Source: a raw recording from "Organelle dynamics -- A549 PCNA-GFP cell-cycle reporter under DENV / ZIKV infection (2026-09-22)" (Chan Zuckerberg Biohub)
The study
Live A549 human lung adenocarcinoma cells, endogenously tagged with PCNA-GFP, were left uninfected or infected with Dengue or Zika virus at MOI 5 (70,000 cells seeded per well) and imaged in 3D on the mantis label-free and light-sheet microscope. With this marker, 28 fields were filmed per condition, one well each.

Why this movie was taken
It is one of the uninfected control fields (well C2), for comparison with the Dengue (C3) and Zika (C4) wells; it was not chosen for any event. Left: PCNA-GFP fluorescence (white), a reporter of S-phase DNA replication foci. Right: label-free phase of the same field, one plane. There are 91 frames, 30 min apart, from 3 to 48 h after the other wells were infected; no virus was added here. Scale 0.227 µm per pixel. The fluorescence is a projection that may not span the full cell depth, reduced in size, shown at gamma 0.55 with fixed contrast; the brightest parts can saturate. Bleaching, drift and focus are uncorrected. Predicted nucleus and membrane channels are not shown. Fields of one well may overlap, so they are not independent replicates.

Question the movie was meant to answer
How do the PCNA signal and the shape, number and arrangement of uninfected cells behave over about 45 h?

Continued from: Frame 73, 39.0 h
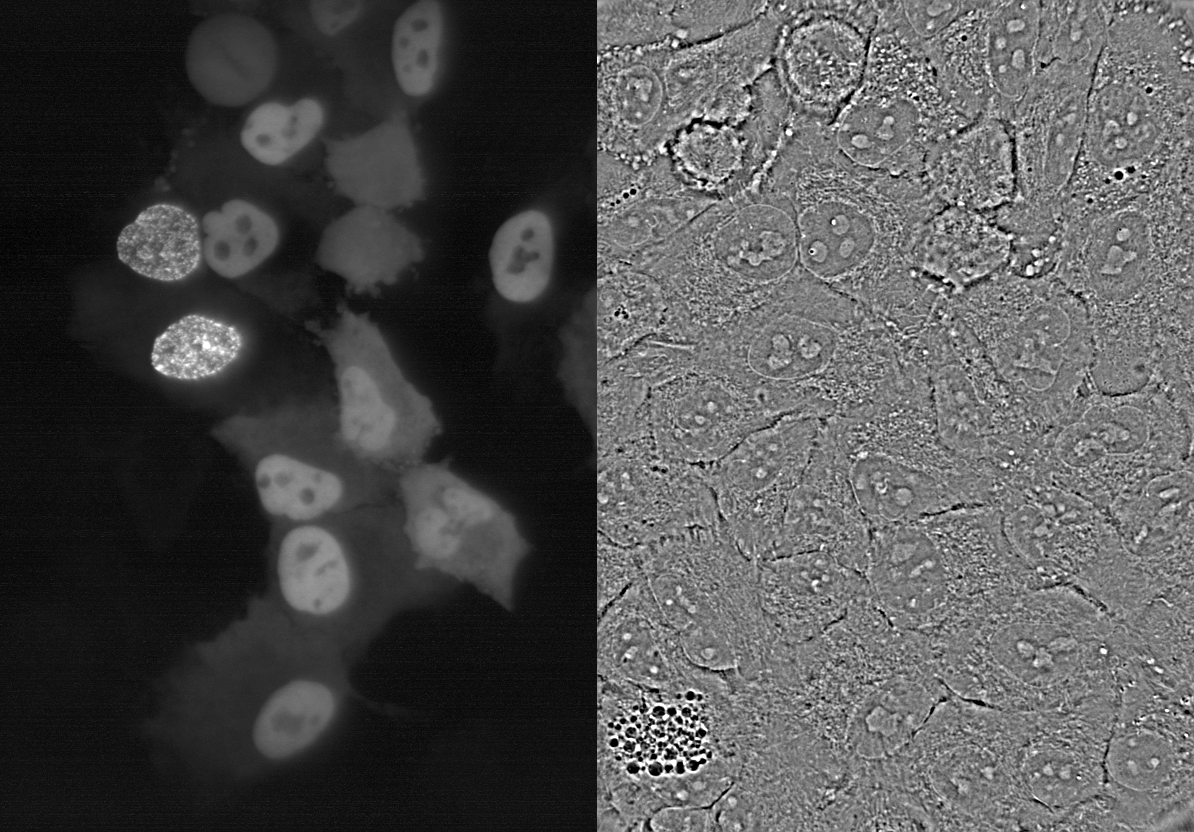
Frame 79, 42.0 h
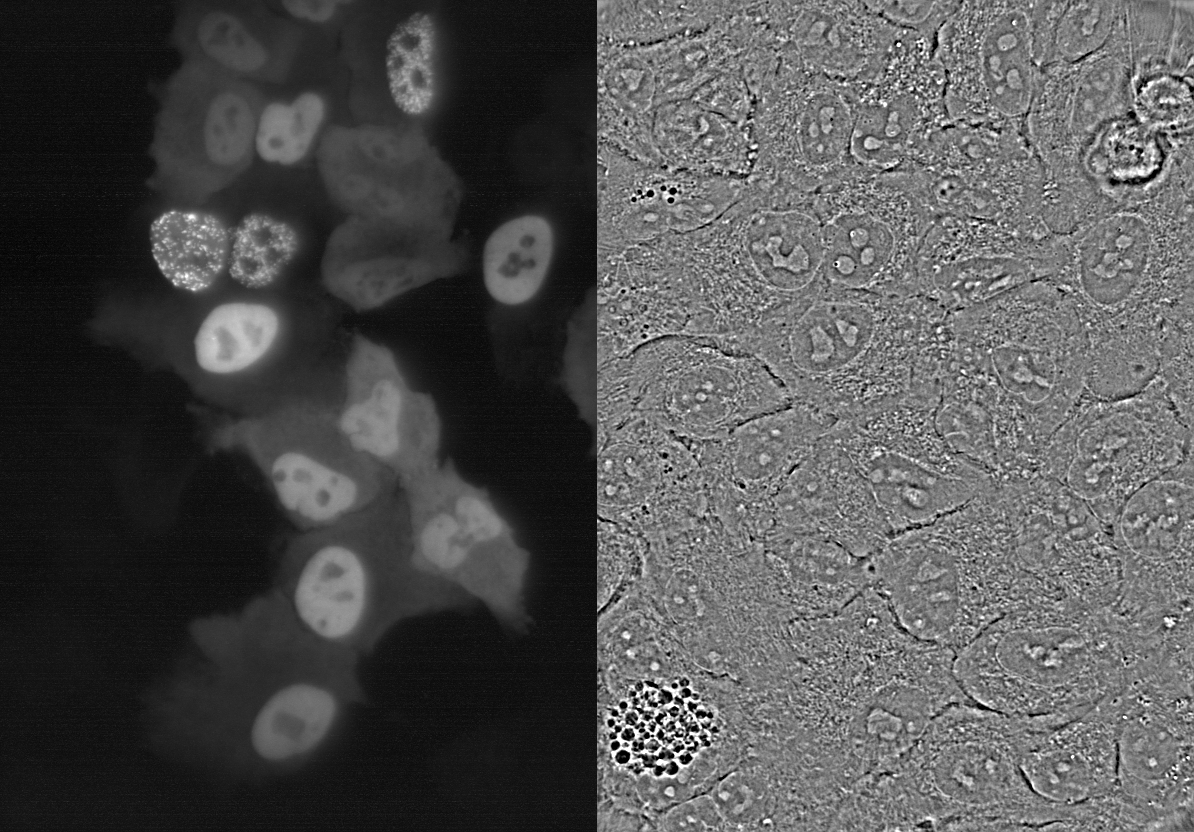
The slow left cell's lower daughter has finished replicating and probably entered G2. Its PCNA gathered into large, bright foci by 40.5 h, fell to a few spots at 41.0 h, mostly at the nuclear edge, and was smooth by 41.5 h, so the last forks terminated and released their clamps within about an hour. S phase lasted roughly 15 h, similar to its mother's. Its sister still replicates, with coarser foci.

Two long-diffuse nuclei have probably entered S. The third nucleus of that cluster and the top right one turned mottled by 41.0 h and carry distinct foci by 42.0 h. Both had been diffuse with a cytoplasmic pool in every frame since 3.0 h, so they spent at least 37.5 h in G1 or quiescence before replicating. The lowest cell's remaining daughter and the neighbour's two, diffuse after 29.5 and 28 h, could likewise be in a long G1.

The lobed top cell cleaved by 39.5 h, about 31.5 h after its own birth. Its daughters have respread; PCNA outlined their nuclei by 40.0 h and is clearly concentrated by 41.5 h. The central lineage's newest daughters flattened, but PCNA is barely concentrated in their nuclei 2 to 3 h after cleavage, so slow recovery is not shared by every late division. A PCNA-dim cell at the upper right drew in by 41.5 h and is now two rounded bodies, probably dividing.

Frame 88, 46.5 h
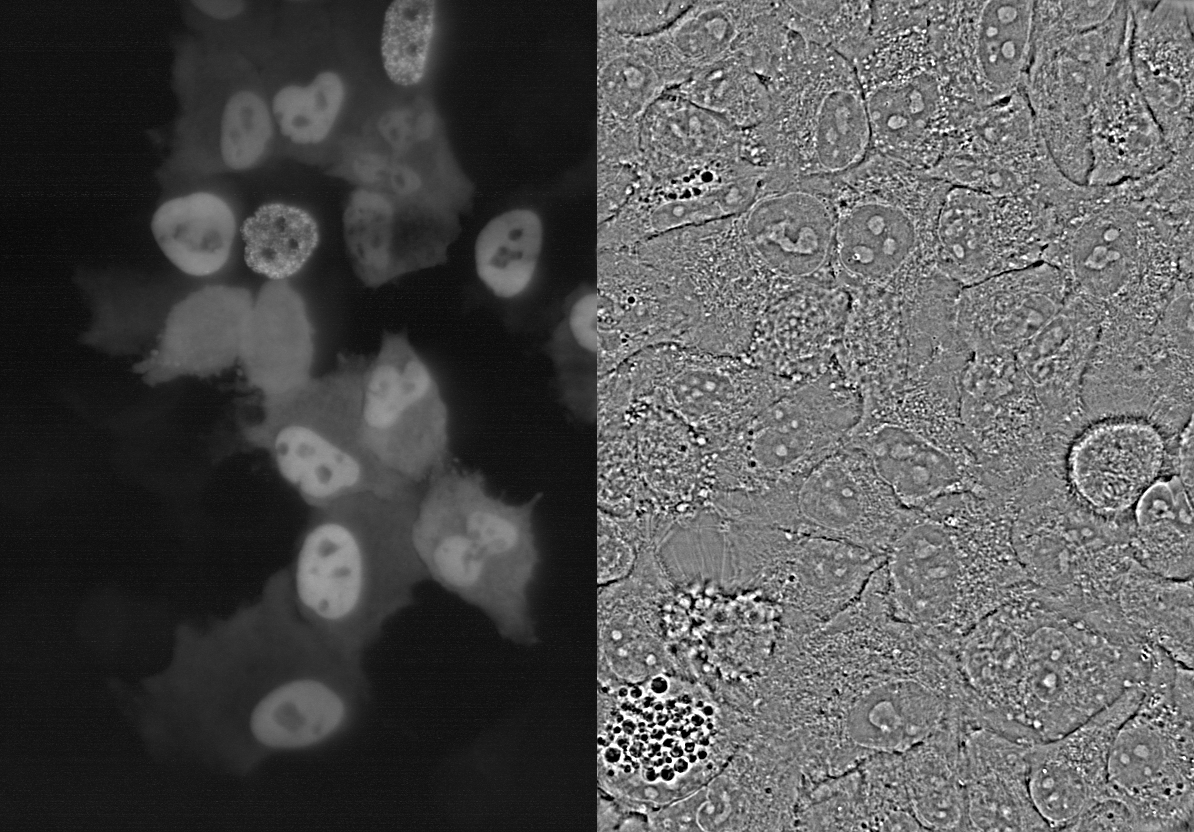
The slow left cell's lower daughter has divided, completing a cycle of about 24.5 h. PCNA stayed nuclear through 45.0 h and filled the contracting cell at 45.5 h, consistent with envelope breakdown; by 46.0 h two blebbing daughters held it throughout, with faint dark patches, probably compact chromosomes excluding it. By 46.5 h they had spread, but PCNA was still even, so any nuclear import has barely begun. Its G2 lasted about 4 h.

Its sister finished replicating within one step: foci had gathered into fewer, larger, late-S sites by 43.0 h and were gone by 43.5 h. S phase thus took about 16 h, again close to its mother's and sister's. The third clustered nucleus and the top right one keep fine foci, confirming S entry. The lowest cell's remaining daughter and the neighbour's two stay diffuse 34 and 32.5 h after cleavage.

PCNA-dim cells keep dividing in the nearly closed sheet, so crowding has not stopped proliferation. The upper-right pair flattened, supporting division; lower-right and central-right cells rounded, then became paired blebbing bodies by 43.5 and 44.0 h. At the left, one cell rounded at 45.5 h and was a blebbing pair by 46.0 h, and one beside the vacuole-packed cell rounded then blebbed by 46.5 h. Another at the right is now round, probably mitotic.

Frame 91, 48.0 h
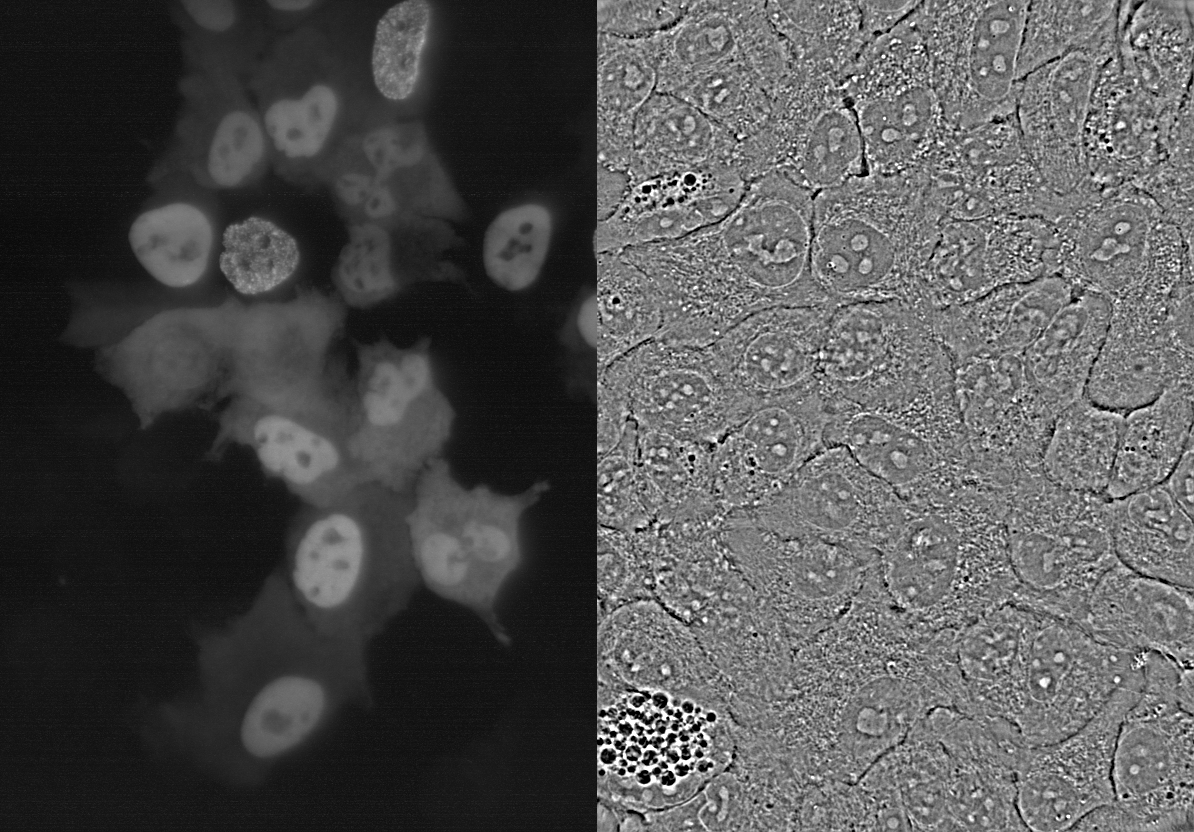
The newest PCNA-bright daughters are entering G1, but their nuclei are rebuilding faster than they regain PCNA. They flattened from 47.0 h, and by 48.0 h rounded nuclei with distinct nucleoli stand out in phase, yet PCNA is only faintly outlined there about 2 h after cleavage. The earliest daughters refilled visibly within about 30 min, and the lobed top cell's were clearly filled by 2 h, so import or retention is probably slower in this division, as in the central lineage's, though flattening and bleaching lower contrast.

Their mother's sister keeps a smooth nucleus with nucleoli about 4.5 h into apparent G2, already slightly longer than her 4 h. The third clustered nucleus and the top right one still carry fine foci, as in ongoing S phase. The lowest cell's remaining daughter and the neighbour's two stay diffuse after 35.5 and 34 h, favouring quiescence or a very long G1. Their nuclear PCNA has not faded, and the neighbour's daughters' roughly doubled; PCNA loss marks quiescence in untransformed cells but not in HeLa cells (PMC5464964), so this cannot decide between the two.

The round PCNA-dim cell became two blebbing bodies by 47.0 h, then flat neighbours sharing a straight border by 48.0 h, confirming division. Uninfected cells thus still proliferate in a nearly closed sheet, with widely varying G1 and G2 but similar long S phases in the lineages followed.

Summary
PCNA clamps DNA at replication forks, so these unsynchronised cells report their cycle stage through PCNA pattern. Foci were fine early in S, coarsened late, and vanished as clamps unloaded, leaving diffuse PCNA in G2. At mitosis the envelope broke down, PCNA filled the rounded cell, and daughters spread as nuclei re-formed. Several bright cells finished S by 5 to 9.5 h and divided between 8 and 14 h. The central cell's daughters were born by 8.5 h, replicated from about 14 to 31 h and divided by 33.5 and 39 h. The left cell divided by 21.5 h; its daughters replicated from about 26.5 h, and one divided by 46 h. A cell born by 8 h in the top pair divided by 39.5 h. These four cycles lasted roughly 24.5 to 31.5 h, with S phases near 14 to 17 h. G1 was about 5 h in two families and 14 h in the top-pair cell, yet two nuclei stayed diffuse from 3.0 to 40.5 h before replicating. Three lower nuclei, one daughter of the lowest cell and two of its neighbour, showed no foci for 34 to 35.5 h; the lowest cell's other daughter left view by about 19 h. PCNA-dim cells also divided, and spreading nearly closed the sheet.

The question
The movie answers clearly for individual cells and partly for the population. Uninfected PCNA cycles between foci (3.0, 24.0 and 37.0 h), diffuse nuclear signal (10.5 h) and whole-cell release at mitosis (7.5, 33.0 and 38.0 h). Cells flatten, round, bleb and respread. PCNA-bright nuclei in view rose from about ten at 3.0 h to nearly twenty at 48.0 h, though cells also cross the field edge. The open gap at 3.0 h was mostly closed by 10.5 h, and by 37.0 to 48.0 h smaller cells met at sharp borders. G1 and G2 look alike without history, dim cells cannot be staged, and one field gives no population rates.

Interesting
1. G1 and G2 varied far more than S. Apparent G2 ran from 2 to about 7 h and differed between sisters that replicated for similar times; the time before S ran from about 5 h to more than 37 h. In RPE, U2OS and H9 cells too, S was the least variable phase (PMC6423720). Unequal inherited damage or checkpoint activity could explain the sisters. I am fairly sure of the timing and of the central daughters' sisterhood. Test with a CDK activity sensor, 53BP1 reporter and lower light dose.

2. Nuclear PCNA returned slowly after some late divisions. Daughters refilled within about 30 min near 9 and 14.5 h, but signal was barely concentrated 1.5 to 2 h after cleavages at 33.5, 39 and 46 h. The division at 39.5 h recovered by 2 h, so late timing alone does not explain it. The daughters born at 33.5 h had deeply lobed nuclei, so faulty nuclear reassembly, slow import, weak retention or light stress are possible. Moderate confidence, since spreading and bleaching lower contrast. Test with an NLS reporter, a lamin marker, FRAP and a late-start, unexposed control.

3. An uninfected PCNA-dim cell at the lower left had a few small round inclusions at 24.5 h, was packed by 31 h, and held larger ones, up to about 3 to 4 µm across, at 48.0 h. Their contrast, opposite to nucleoli, suggests fluid vacuoles, but lipid is possible. Similar packed inclusions occur in two other control fields of this well, in one already at 3 h, so they do not need virus. Vacuoles are reported in Zika-infected neural progenitors (PMC7697661), so this matters as a control. Their identity is not certain. Test with LAMP1, dextran and lipid dyes.

